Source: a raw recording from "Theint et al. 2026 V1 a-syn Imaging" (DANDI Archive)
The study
Lewy body dementias involve alpha-synuclein aggregates in cortical neurons and impaired visual perception. Thy1-jRGECO1a mice received alpha-synuclein pre-formed fibrils, which seed aggregates, or a control solution in primary visual cortex (V1), and were imaged awake through a cranial window over the following months.

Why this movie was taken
It is one of many recordings of spontaneous or visually evoked activity, not chosen for what it shows. Mouse 329, awake and head-fixed, 2 months after injection; which injection is not stated. Upper layers of V1. jRGECO1a brightens in neurons and their processes when they fire; it does not report aggregates. Left: fluorescence, fixed contrast. Right: same field, rise above each pixel's 30th percentile in this clip, black 0% to white +118%; faint flickering grain is photon noise. By protocol, gratings drifting in one of 8 directions were shown to the opposite eye for 1 s, with 3 s of gray between; onsets and directions are not in the file. A 59.6 s excerpt, 150 frames 0.4 s apart, each averaging 4 raw frames (10 Hz). Pixels 1.1 µm. Rigidly aligned; motion in depth remains. Image smoothed; may be rotated or mirrored.

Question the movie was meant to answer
How are spontaneous and visually evoked neuronal activity affected, if at all, by cortical alpha-synuclein pathology?

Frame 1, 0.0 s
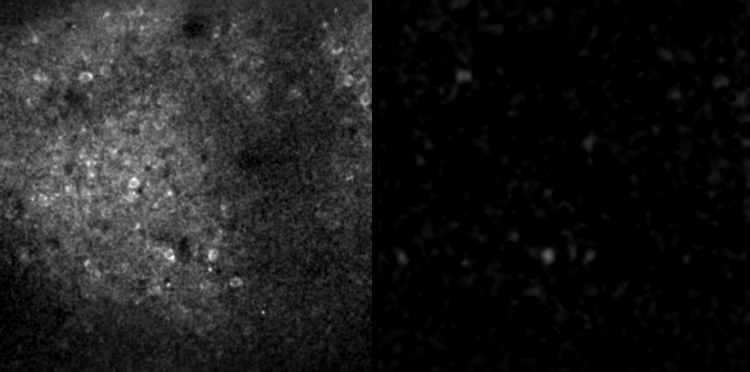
Layer 2/3 of visual cortex is probably what we are looking at: excitatory pyramidal neurons, since Thy1 drives jRGECO1a mainly in these cells [PMC6181368], packed among their own dendrites and axons. The indicator is largely kept out of the nucleus, so the best-labelled somata appear as small rings. The haze between them is neuropil, and the dark gaps are probably blood vessels or their shadows. When a neuron fires, voltage-gated channels admit calcium, which binds jRGECO1a and brightens it. In Thy1-jRGECO1a mice the signal halves within about 110–180 ms once a visual response ends [PMC6181368], so a flash can fade within one 0.4 s frame and a soma that stays bright must keep spiking. In healthy mouse V1, upper-layer cells fire sparsely, many prefer particular grating directions, and local inhibition limits how many join in. The experiment asks whether seeded alpha-synuclein changes that balance, but this animal's injection is unstated and aggregates are invisible here, so the clip alone cannot assign a cause.

At this moment the network is nearly silent. A few somata sit modestly above baseline, clearest in a ring-shaped cell beside a dark gap in the lower part of the labelled patch, with a weaker one in the upper part. These could be fresh, weak events or the decaying tails of earlier spikes. The neuropil shows no coordinated rise, so no population-wide response is under way.

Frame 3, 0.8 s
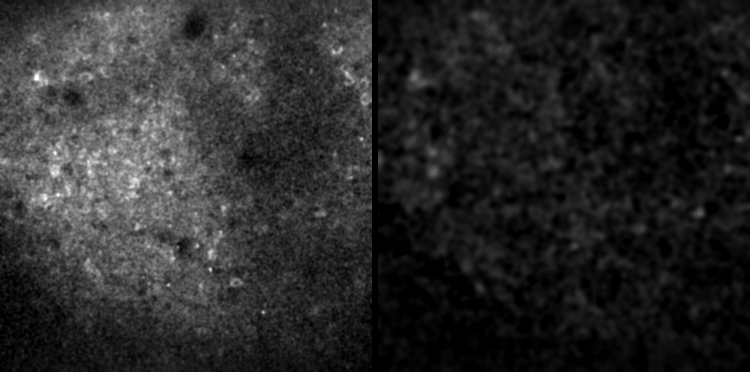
Neuropil rises broadly between 0.4 and 0.8 s, by roughly 15%, after the field had been quieter still. Many axons and dendrites have probably become active together, as they would at a grating onset or with a burst of arousal or running; with no stimulus times, I cannot choose. Few somata stand out: one near the upper dark gap and a small cluster at the side of the densely labelled patch are clearest. Shared input with few cells reaching strong firing would fit sparse layer 2/3 coding.

The ring-shaped cell beside the lower dark gap that was raised at 0.0 s has meanwhile sunk back to baseline over two frames, the course expected when a neuron stops spiking and pumps its calcium out. The tissue's resting structure is otherwise as sharp as before, so a change of focal depth is not needed to explain either the fading cell or the wider rise.

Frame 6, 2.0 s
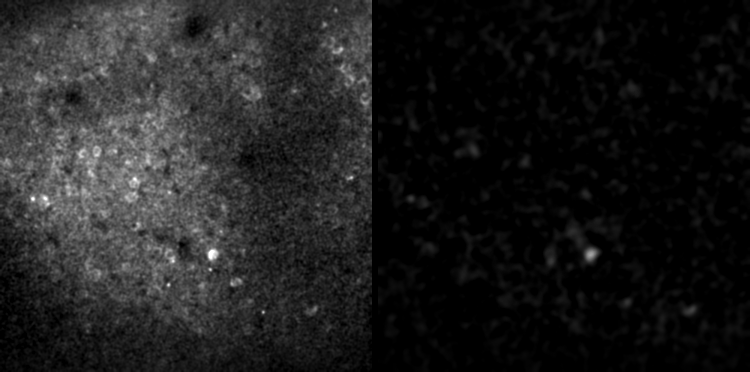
A small ensemble of layer 2/3 neurons fired together and then mostly fell silent. By 1.2 s, two neighbouring somata in the densely labelled patch (the ring pair), another beside one of the upper dark gaps (the upper-gap cell) and one on the opposite side of the lower gap from the cell active at 0.0 s (the lower-gap neuron) had brightened sharply, with a few weaker cells. The upper-gap cell had largely faded by 1.6 s, and the pair faded to faint rings by 2.0 s. Those rings are still in focus, so their flash was probably a short burst followed by calcium clearance. The lower-gap neuron stays bright; with so fast an indicator, it must have gone on spiking.

The neuropil stayed raised through 1.6 s, then dropped across the field, so many axons and dendrites probably fell quiet together. Broad input recruiting few cells, for about a second, would suit a grating response, but a spontaneous or arousal-linked event fits equally well.

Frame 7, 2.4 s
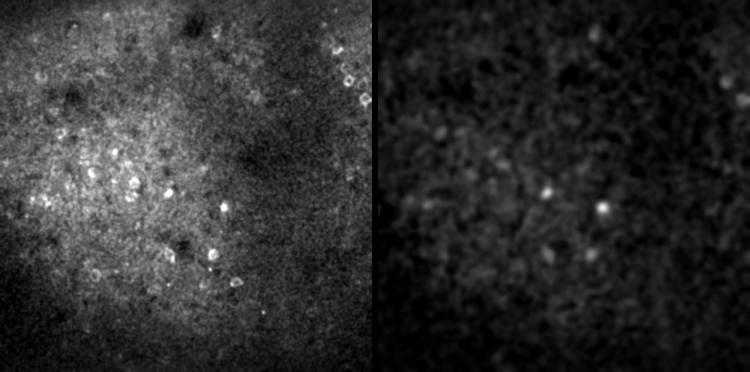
A different set of layer 2/3 neurons now appears active, while the lower-gap neuron winds down. Two somata, one at the edge of the densely labelled patch and one just inside it, barely visible at 2.0 s, have become compact and bright within 0.4 s, suggesting fresh bursts. The lower-gap neuron remains visible but has lost much of its signal, as expected when its spiking slows and calcium is pumped out.

Neuropil has risen again across the patch, by more than 10% in a single step, and the ring pair and upper-gap cell that led the first rise take no part. The resting structure of the tissue has not changed, so this is probably a second recruitment with different members rather than new tissue coming into focus. The two rises are too close together to be responses to successive grating onsets 4 s apart; a stimulus-offset response, arousal or locomotion could explain one of them.

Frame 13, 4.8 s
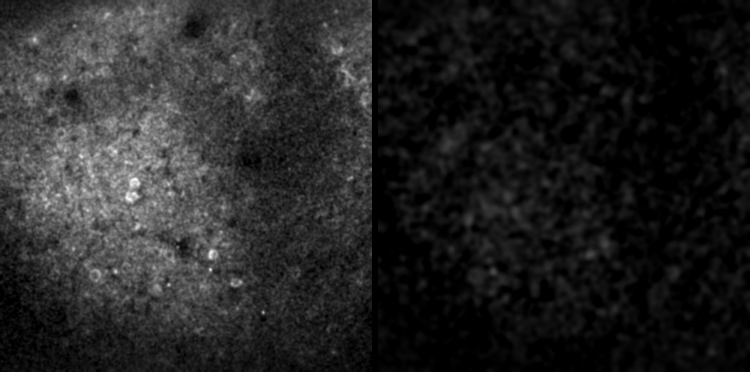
Layer 2/3 neurons fired one after another rather than together, and the local network then quietened. The two somata bright at 2.4 s dimmed by 2.8 s and were near baseline by 3.2 s. A neuron beside the other upper dark gap, not the upper-gap cell that flashed at 1.2 s, brightened as they dimmed, peaked at 3.2 s and was much dimmer by 4.0 s. A soma near the opposite upper margin, in the field's corner, rose from 3.2 s, stayed bright through 4.0 s and then decayed; with a fast indicator, that plateau suggests a longer burst.

Neuropil peaked near 3.2 s, about 15% above baseline, stayed raised until about 4.0 s and has mostly subsided by 4.8 s, so shared input to the area probably faded. It outlasted a 1 s grating, and the lower-gap neuron and ring pair that answered the first rise stayed largely out of it. Staggered firing lasting about two seconds suits arousal, movement or ongoing cortical activity better than a second visual response.

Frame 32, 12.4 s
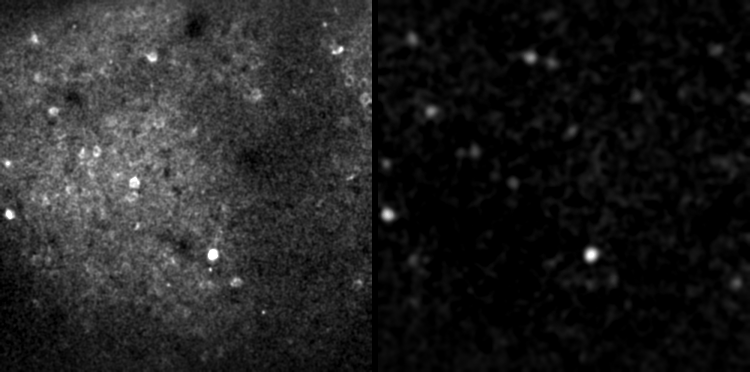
Layer 2/3 has moved from a quiet spell into two kinds of firing: individual neurons taking turns, and one grouped recruitment near 9.2–10.0 s. Almost no soma stood out at 6.0 s, although a lower-patch cell burst at 5.6 and again at 6.4 s. At 7.6 s one of the ring pair that flashed together at 1.2 s fired strongly while its partner stayed at baseline, so the two can fire separately.

From 9.2 s the lower-gap neuron, the upper-gap cell, the upper of two apposed patch somata and a few others were active together, with only a small neuropil rise. The first two had also flashed together at 1.2 s, 8 s earlier, or two grating cycles. The lower-gap neuron then fell silent at 11.2–11.6 s and is bright again now. A cell at the patch's outer edge did the reverse: bright at 8.8 s, dim while the group fired, bright again from 11.2 s.

The grouped event would suit a grating response; the solitary bursts between look spontaneous. Cells tuned to different directions would also take turns.

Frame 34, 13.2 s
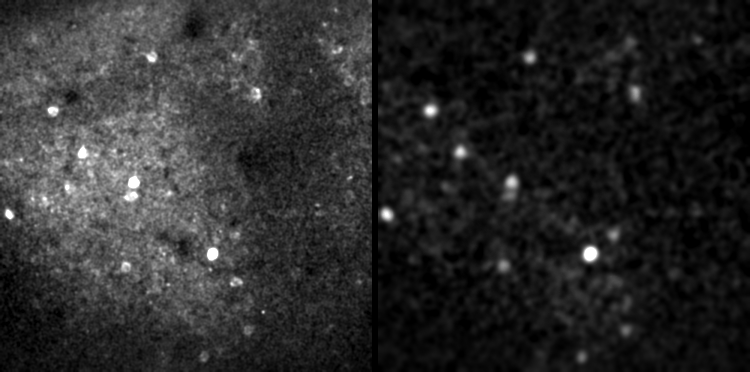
Layer 2/3 is probably being recruited by shared input again, with more neurons joining those already firing. Neuropil rose by about 7–8% across the field by 12.8 s, so calcium entered many axons and dendrites together. The lower-gap neuron, already bright at 12.4 s, now sits at the ceiling of the display, so it is still spiking hard.

By 13.2 s the upper-gap cell, two closely apposed somata in the densely labelled patch and one of the ring pair had brightened clearly, with weaker cells scattered around. The ring pair has swapped roles: the member raised at 12.0 s has decayed to rest as its partner bursts, so even neighbours answer different inputs.

The upper-gap cell, this ring-pair member and the lower-gap neuron also flashed together at 1.2 s, 12 s earlier, and two of them did so at 9.2 s. Spacing in whole multiples of 4 s, with the same members returning, favours a grating over an arousal-linked event, though onsets are not recorded.

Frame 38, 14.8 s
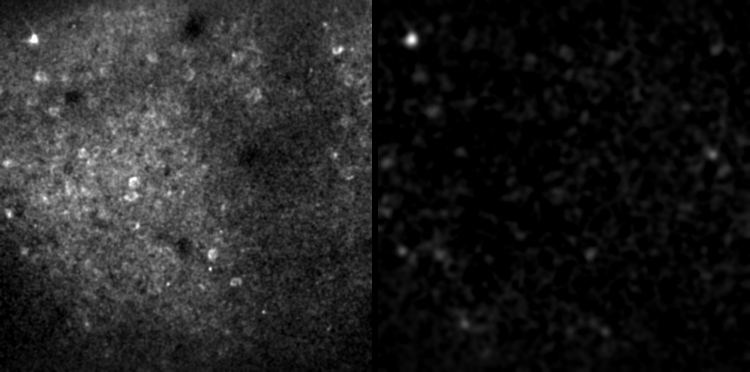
Layer 2/3 is returning to quiet after its shared recruitment, with neurons dropping out at different times. Neuropil fell back by 13.6 s, so broad input probably lasted about a second, as a 1 s grating would provide. The upper-gap cell dimmed in the same step, while one of the two apposed patch somata peaked and its partner dimmed. The bursting ring-pair member peaked at 14.0 s, and the lower-gap neuron wound down from then. Because jRGECO1a loses half its signal well within one frame, these somata outlasted the input by continuing to spike rather than by slow calcium clearance. The apposed pair and the lower-gap neuron remain as rings at 14.8 s, as cells at rest should.

One neuron at the field's corner beyond the upper-gap cell went the other way, brightening stepwise from 14.0 s to a strong signal at 14.8 s, probably through repeated spiking. It had also fired late at 3.6–4.0 s, after the first recruitment had passed. With neuropil low, this looks like individual firing rather than renewed recruitment.

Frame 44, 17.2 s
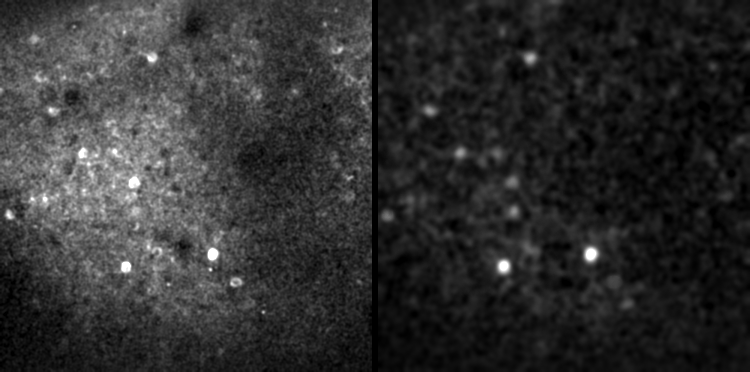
Layer 2/3 went from individual neurons taking turns to another shared recruitment, stronger than that at 13.2 s. The corner neuron had dimmed sharply by 15.2 s. The upper-gap cell flickered at 15.2 s. At 15.6 s two other neurons took over: one beside the other upper dark gap, and the cell at the patch's outer edge, which decayed slowly enough to suggest a longer burst. Both had also been active around 8.4–8.8 s and dim when the group fired at 9.2 s, so they seem to prefer the gaps between recruitments.

Neuropil stayed near baseline, dipped at 16.0–16.4 s, then climbed by about 12% at 17.2 s as several patch somata brightened together. The lower-gap neuron climbed from 16.4 s, before the broad rise. A lower-patch neuron went from rest to very bright within 0.4 s, a strong burst.

The abrupt bursts at 13.2 and 17.2 s are 4 s apart, and the recruitments at 1.2 and 9.2 s fall on the same schedule. Only the slot near 5.2 s passed without one. A visual trigger is now the better explanation, though direct stimulus times are missing.

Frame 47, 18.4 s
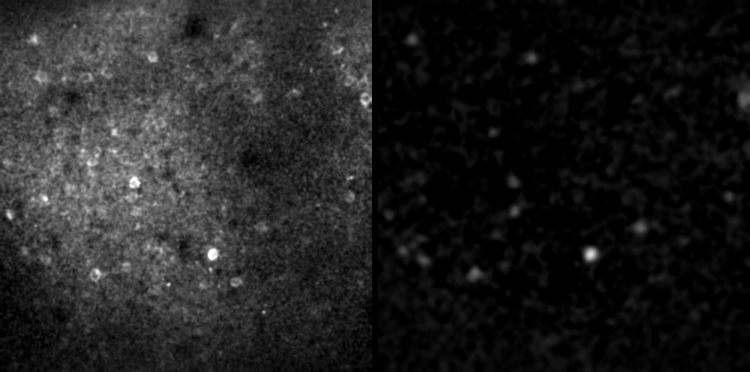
Layer 2/3's shared recruitment peaked at 17.6 s and then collapsed, leaving most of the network quiet by 18.4 s. Neuropil, about 18% above baseline at 17.6 s, and many patch somata brightened together, but the neurons were not in step: the lower-patch neuron was already fading, while another patch soma peaked at 18.0 s. Brief common input reaching cells with different latencies and burst lengths could produce this spread; local inhibition may have helped end it, but is not visible here.

The lower-patch neuron's faint ring persists, so its flash was a short burst followed by calcium clearance. The lower-gap neuron stayed brightest through 18.0 s and has dimmed only partly, so it is still spiking while its neighbours rest. The neuropil drop came within about 0.8 s across densely and sparsely labelled tissue alike, as expected when shared input stops.

The neuropil peaks were 4.4 s apart but the sharpest somatic bursts 4.0 s apart, so at 0.4 s sampling the interval agrees with the grating cycle.

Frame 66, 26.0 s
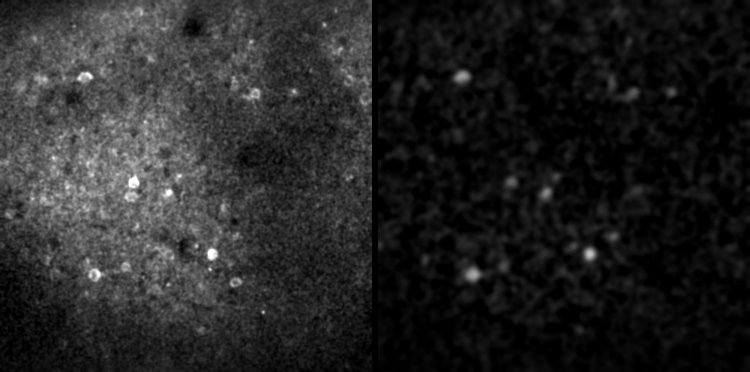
Layer 2/3 fell nearly silent, then recruited a changing set of neurons, with one abrupt switch between groups. The lower-gap neuron wound down in steps and lost its calcium signal by 20.4 s, resting as a dim ring until 24.8 s. Near 21.2 s, when another grating was due, the cells that had answered earlier ones stayed almost flat.

Neuropil climbed gradually from 22.8 to 24.8 s, by about 7%. During this climb the patch-edge soma last bright at 2.4 s flashed at 24.0 s, a second lower-patch neuron burst at 23.6–24.0 s, and several upper somata and the outer-edge cell lit up by 24.4–24.8 s. At 25.2 s the lower-gap and lower-patch neurons burst within one frame while several of those upper somata and the outer-edge cell dimmed. The second lower-patch neuron rested from 24.4 s and burst again at 26.0 s. In the apposed pair first one member and then the other was raised, so they too fire separately.

The switch came 8 s after the burst at 17.2 s, as a grating response would; the slow neuropil climb before it is more likely arousal or ongoing activity.

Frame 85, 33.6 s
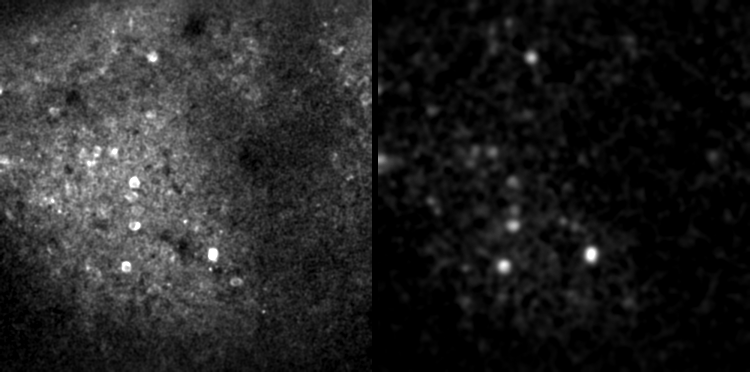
Layer 2/3 alternated between two groups of neurons, with shared recruitments at 29.2 and 33.2 s. Before them, as the lower-gap neuron fell silent, the cell across the gap from it fired one strong burst at 26.8 s. At 29.2 and 33.2 s neuropil rose by about 8% and the lower-gap and lower-patch neurons fired both times, so common input repeatedly reached the same cells. Other members changed: one of the apposed pair and one of the ring pair burst at 29.2–29.6 s, whereas a patch soma that had been quiet joined only at 33.2 s. Differing direction preference would explain that turnover.

The lower-gap neuron then stayed bright to 31.6 s with little neuropil signal, so it fires without broad input too. The outer-edge cell was bright at 28.8 and 31.2 s but dim during both recruitments. Being silenced when others are driven suits a neuron inhibited by gratings; such 'offsemble' cells are known in awake mouse visual cortex [PMC11015011].

Recruitments at 13.2, 17.2, 25.2, 29.2 and 33.2 s all fall on one 4 s schedule, so gratings probably drive them.

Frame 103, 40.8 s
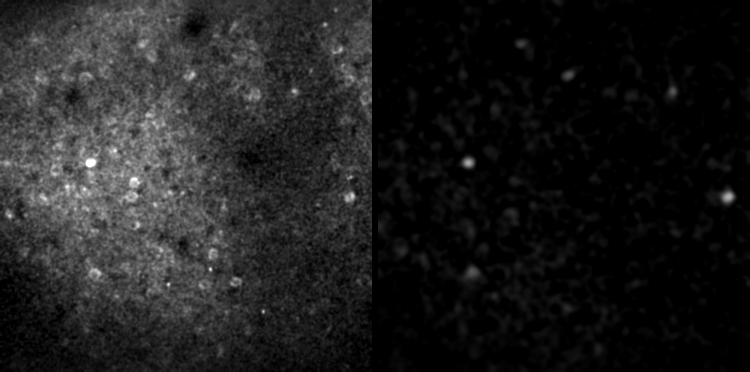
Layer 2/3 left its grating-like recruitment and returned to the group of neurons that fires in between, with one broad neuropil rise that drove few somata. By 34.8 s, neuropil had fallen and the lower-gap neuron had dimmed; it has rested ever since. A neighbouring soma below it fired strongly at 35.6–36.0 s and was back near rest by 38.4 s.

Neuropil rose at 36.4 s and again, by about 8%, at 37.2–37.6 s, exactly one 4 s cycle after 33.2 s. The lower-gap neuron ignored it, as it had ignored the slots near 5.2 and 21.2 s, 16 s apart. If directions were shown in order, every fourth grating would share an orientation, and this one would be poorly matched to these cells. The cells at both lateral margins dimmed together from 36.8 to 38.0 s and then recovered, as they had around earlier recruitments. Suppression by the grating explains this, so the rise need not be only subthreshold input.

With neuropil low at 40.0 s, a patch neuron brightened to a strong burst at 40.4 s and has begun to decay, while the far-margin cell is dimming too.

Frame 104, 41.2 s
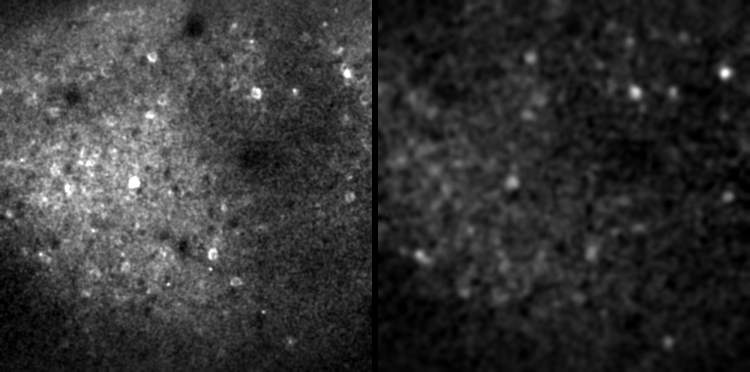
Layer 2/3 has entered another broad recruitment: within 0.4 s neuropil rose by nearly 18% across the patch and, more weakly, beyond it. The lower-gap neuron and a soma in the upper field were already visible as dim rings at 40.8 s and brightened in place, so they have probably begun spiking. One of two apposed patch somata also brightened, while its partner, which had fired at 40.0–40.4 s, has decayed to rest. Two somata near the upper margins are newly bright.

The patch neuron that peaked at 40.4 s has fallen back to baseline in two frames, the fast clearance expected of jRGECO1a. The far-margin neuron is dimming as well, as it and the opposite margin cell have done at earlier recruitments. The field has therefore switched from cells active during gray to cells driven by the stimulus, rather than moved in depth.

Recruitments at 29.2, 33.2, 37.2 and now 41.2 s keep to 4 s intervals, as the grating cycle predicts. Arousal may add to the unusually large neuropil rise, but cannot easily explain such regular timing.

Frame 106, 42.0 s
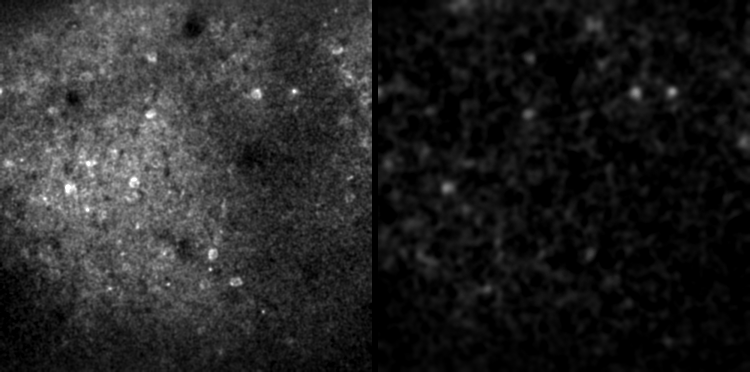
Layer 2/3's broad recruitment was brief: shared activity was already ebbing by 41.6 s and mostly gone by 42.0 s, while a few neurons outlasted it. As neuropil fell, several other patch somata brightened at 41.6 s, but most faded within one frame. One patch neuron, dim at 41.2 s, stayed bright through 42.0 s, probably because it fired later or longer. Such staggering suits common input reaching cells with different thresholds and latencies, with inhibition possibly curbing the rest.

The lower-gap neuron and the bright member of the apposed pair dimmed to rings that remain visible, so their calcium has been cleared. The brightest upper-margin cell lost most of its signal within one frame, as a short burst should with an indicator that decays this quickly. Neuropil raised for under a second follows what a 1 s grating would deliver, and its onset on the 4 s schedule makes that more likely than a chance arousal or movement event.

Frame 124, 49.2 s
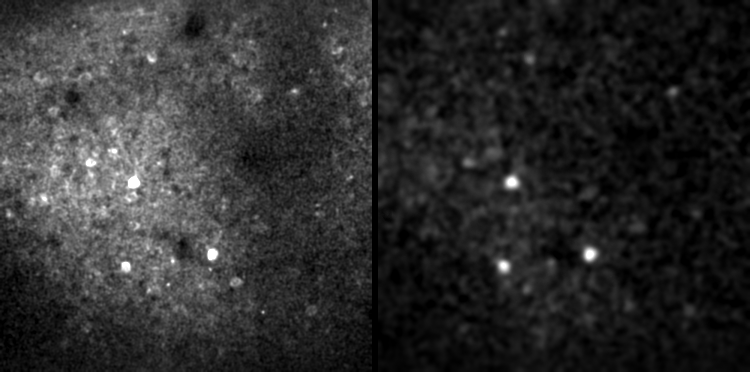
Layer 2/3 fell quiet, then recruited two partly different sets of neurons, at 45.2 and 49.2 s. By 44.4 s neuropil was low and a far-margin cell, of the kind active between recruitments, stood out alone. At 45.2–45.6 s the lower-gap neuron, the upper-gap cell and one of the ring pair fired, the same trio as at 13.2 s, while neuropil rose mainly around the lower-gap neuron. That halo could be its own dendrites or local input. Now neuropil is raised much more widely, and three somata are very bright: the lower-gap neuron, one of the apposed pair and a lower-patch neuron. Broad input driving few cells to burst fits sparse coding.

Between these, a second lower-patch neuron fired strongly at 46.4–47.6 s with little neuropil signal. The lower-gap neuron was at rest at 43.2 and 48.0 s, so both its flashes are fresh bursts. The apposed pair's bright member was also modestly raised at 45.6 s; its partner is now a dim ring, again showing independence.

Recruitments at 41.2, 45.2 and 49.2 s stay on the grating schedule, and the change of membership from one to the next is what direction-tuned cells would produce.

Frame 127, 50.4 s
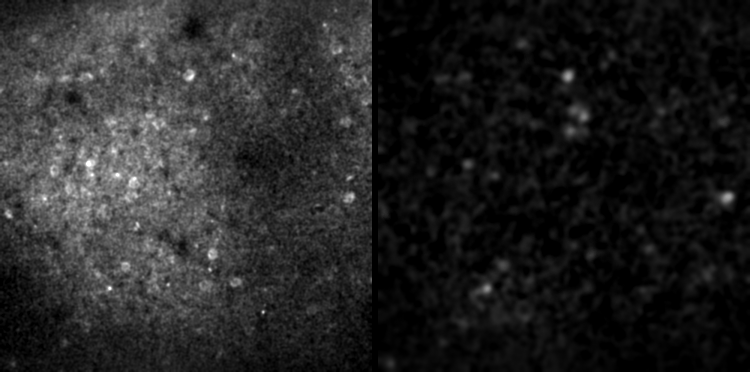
Layer 2/3's broad recruitment is ending, with the three strongly firing neurons switching off at different times while another group takes over. The active member of the apposed pair lost much of its signal by 49.6 s. The lower-gap and lower-patch neurons held theirs, still strong at 50.0 s, and collapsed only by 50.4 s, so they fired for about a second. All three remain as rings, so their calcium has been cleared after bursts of different length.

Neuropil eased at 49.6 s, rose again at 50.0 s and is low now, so shared input probably came in two close waves and ended within about 1.2 s. Another patch soma peaked at 50.0 s, compatible with varied latencies.

As the driven cells fell silent, the soma beside the other upper gap and a far-margin neuron brightened in place, with several upper-field somata. These neurons had dimmed during recruitments and recovered afterwards before, so their return looks like release from suppression as the grating gives way to gray. The timing makes a grating response likely; arousal could still contribute.

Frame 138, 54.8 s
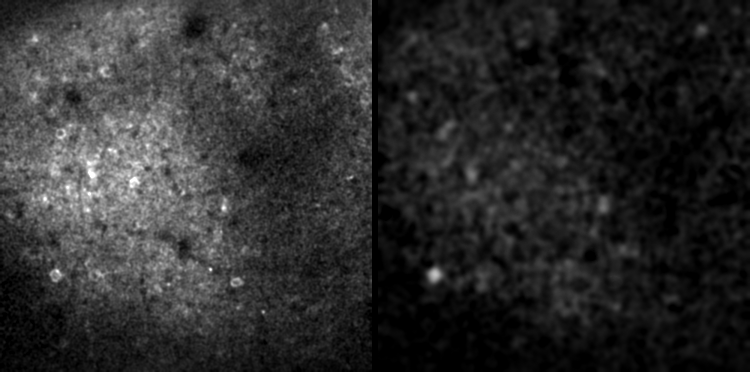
Layer 2/3 fired sparsely, fell nearly silent, and has now received another broad recruitment in which few cells burst. The soma beside the other upper gap stayed bright from 50.4 to 52.0 s and had dimmed by 53.2 s; the far-margin neuron had faded by 51.2 s. Several upper-field somata, bright at 52.8 s, were mostly gone by 53.2 s. Neuropil stayed low throughout, favouring individual firing.

The schedule predicted a grating response near 53.2 s. The lower-gap neuron did not answer, but the cells active between recruitments dimmed then, and one upper-field soma flashed at 53.6 s. The slots near 5.2, 21.2 and 37.2 s were also weak, each 16 s apart. With eight directions shown in order, every fourth grating would share an orientation, so this weak slot fits the grating interpretation.

At 54.0 s almost nothing was active. By 54.8 s neuropil had risen by over 10% across the patch and upper field, yet only one patch-edge soma is very bright. This rise is well over a second late for the schedule and, like that at 2.4 s, leaves the usual grating-driven cells out, so arousal or movement is the likelier source.

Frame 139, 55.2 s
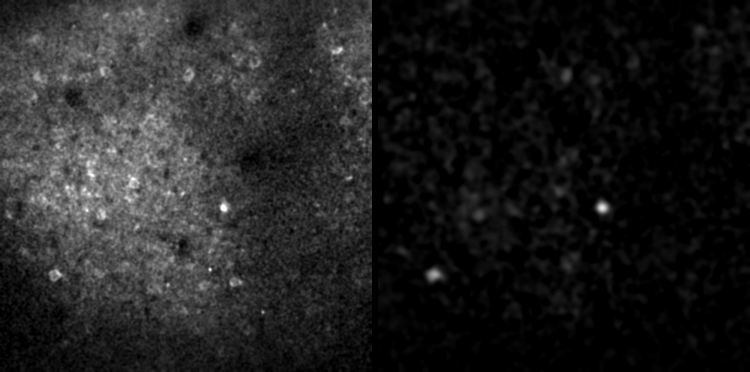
Layer 2/3's broad recruitment has already collapsed, leaving two neurons firing well above the rest. Neuropil fell back across the patch and upper field within 0.4 s, so any shared input was brief, under about 1.2 s in all. The patch-edge soma that stood out at 54.8 s has dimmed only modestly. A soma on the opposite edge of the patch, modestly raised then, is now the brightest cell. It was already visible and brightened in place, so a fresh burst is likely.

This opposite-edge neuron also fired at 2.4 and 24.0 s, both outside the 4 s schedule and both while neuropil was climbing. The usual grating-driven neurons, including the lower-gap neuron, are silent. The same cell returning in these off-schedule events suggests that they share a non-visual drive, such as arousal or a brief movement; in other mice, small fidgets are broadcast to many visual cortical neurons without altering their visual responses [PMC9512619]. No record of behaviour is available to test this.

